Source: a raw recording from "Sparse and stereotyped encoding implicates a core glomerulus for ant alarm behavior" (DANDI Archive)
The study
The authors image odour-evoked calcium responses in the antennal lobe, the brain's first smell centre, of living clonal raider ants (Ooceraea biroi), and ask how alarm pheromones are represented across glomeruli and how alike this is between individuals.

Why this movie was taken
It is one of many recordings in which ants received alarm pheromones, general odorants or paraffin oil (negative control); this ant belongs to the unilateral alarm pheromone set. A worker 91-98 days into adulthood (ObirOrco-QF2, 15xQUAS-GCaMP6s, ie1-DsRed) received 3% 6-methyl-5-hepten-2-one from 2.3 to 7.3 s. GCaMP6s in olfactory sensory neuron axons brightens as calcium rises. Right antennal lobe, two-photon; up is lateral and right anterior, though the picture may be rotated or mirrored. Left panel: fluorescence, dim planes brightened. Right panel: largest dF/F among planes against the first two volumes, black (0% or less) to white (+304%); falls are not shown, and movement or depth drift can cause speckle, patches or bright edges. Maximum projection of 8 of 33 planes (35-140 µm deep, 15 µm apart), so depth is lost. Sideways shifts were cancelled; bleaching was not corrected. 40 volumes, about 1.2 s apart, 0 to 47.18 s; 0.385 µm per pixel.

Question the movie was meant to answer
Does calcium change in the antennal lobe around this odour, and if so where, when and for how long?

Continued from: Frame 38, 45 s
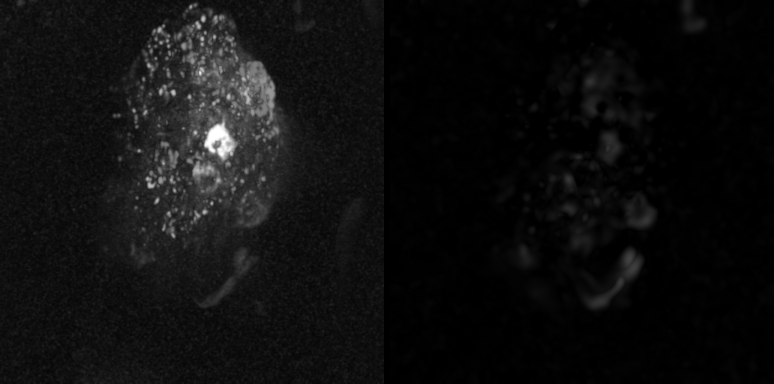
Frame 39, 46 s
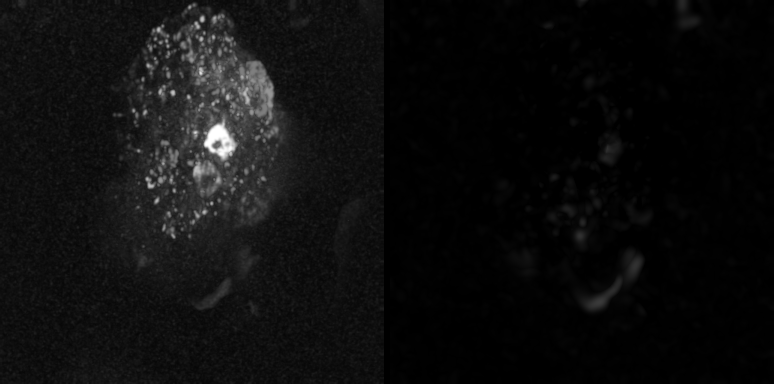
The antennal lobe quietens as nearby tissue shifts again, and no convincing new odour input appears about 39 s after offset. The cup-shaped dF/F at the anteromedial patch drops to a faint crescent within one volume, while the patch itself loses its crisp outline. Its axon terminals would probably clear calcium more gradually, so this supports the displacement favoured at 45 s. The haze lateral to the brightest central glomerulus-sized patch and the blurred posteromedial spot fade too, as the medial strand's forked curve breaks up.

A diffuse medial signal tightens into a small spot among the grains. It was already present at 45 s, so refocusing explains it better than a newly active glomerulus.

The brightest central patch keeps a weaker, less even signal while its surroundings darken. Lingering calcium from spontaneous receptor neuron firing remains possible, but so does depth drift. The odour-linked posterior patch shows no distinct return.

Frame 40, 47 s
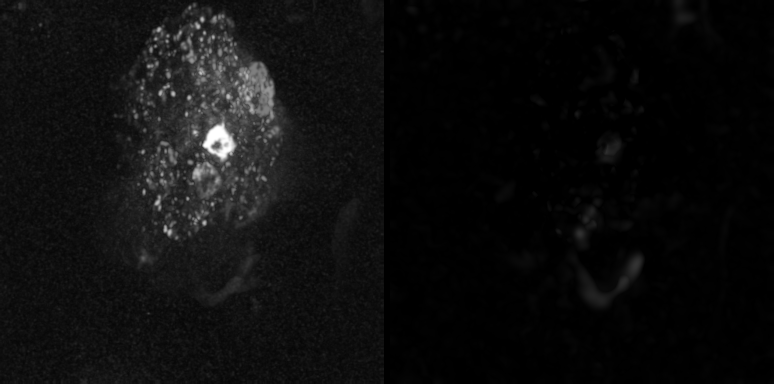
The antennal lobe ends the recording near rest, with the tissue beside it still moving and no convincing new odour input some 40 s after offset. The medial strand's separate pieces rejoin into a V, the anteromedial patch loses its rounded form to oblique streaks, and its dF/F crescent fades. The medial grains' signal gathers into a small cluster beside the spot seen at 46 s; with the strand moving nearby, displacement explains this better than a newly active glomerulus.

The brightest central glomerulus-sized patch stays raised by about 20%. Its signal is uneven but fills most of the patch around a small dark core, so its form does not separate depth drift from spontaneous receptor neuron firing.

Over the whole movie, only the posterior patch rose and fell with the odour: up from 4-5 s, highest at about 8 s, half gone by 13 s and near rest by 17-19 s. That fits brief, sparse input, probably to one glomerulus. Movement could still hide weaker responses, and only a paraffin oil control would show how much of it the air pulse alone can cause.

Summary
Olfactory sensory neurons carry odour signals from the antenna to antennal lobe glomeruli, where GCaMP6s reports calcium in their axon terminals. At rest (0 s), two central glomerulus-sized patches and one at the lobe's edge were already bright. The odour ran from 2.3 to 7.3 s. One patch about 6 µm across, near the posterior margin, rose between 4 and 5 s, peaked near 40% dF/F at about 8 s, was down to half by 13 s and was near rest by 17-19 s. This is what terminals of one receptor neuron type would do as odour arrives and clears.

Most later change looked mechanical. A strand outside the lobe repeatedly changed shape, and a jolt displaced the lobe from about 31 to 35 s, producing strong false signals at its margin. The brightest central patch crept up to about 10% dF/F after the odour, stepped up at 18-19 s, reached about 50% by 28-30 s, stepped down across the jolt and ended near 20%. It stayed quiet during the odour, which argues against direct odour input; spontaneous firing and depth drift both remain possible.

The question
Yes, in one place. Calcium very probably rose in one posterior patch, likely one glomerulus or part of one, from 4-5 s, about two to three seconds after odour onset. It faded between 8 and 17 s, outlasting the odour by several seconds. The evidence is in the 4-17 s volumes; those shown again (0, 19, 30, 40, 47 s) show only the baseline and the later signals. A second trial of the same odour in this ant supports it: a patch in the same place rose at the same time, to about 35%, and faded over a similar time. It also rose, more weakly and about a second later, to 4-methyl-3-heptanol, so it is not selective for one alarm odorant. Detectable input looked sparse, as reported for two other alarm odorants in this species [PMC11265976], but movement leaves weaker responses undetectable. Paraffin oil controls in this ant would show whether the air pulse alone contributes.

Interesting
1. The brightest central patch gains dF/F late (19, 30, 40 s), as much as the posterior patch did to the odour. Its receptor neurons might fire spontaneously, loading their terminals with calcium. Confidence is low: it often changes with the band beside it and steps down across the jolt, and in this ant's repeat trial patch and band also came and went together, which fits depth shifts. Long no-odour recordings with a calcium-insensitive reference marker, before and after cutting the antennal nerve, would test this.

2. That patch is bright at rest, with a darker core. Its neurons may have high resting calcium, strong transgene expression or dense axons. The core could mean that terminals occupy the outer glomerulus, as in honeybees, or could be a trachea. The pattern is clear, its cause uncertain. Staining GCaMP, axons and synapses in the same brain would separate these.

3. The medial strand alternates between recurring shapes, including U, V and fork. Gut or muscle contractions probably move it; I am confident of movement, not of its source. Faster imaging with muscle and gut labels, plus muscle relaxation, would test this.

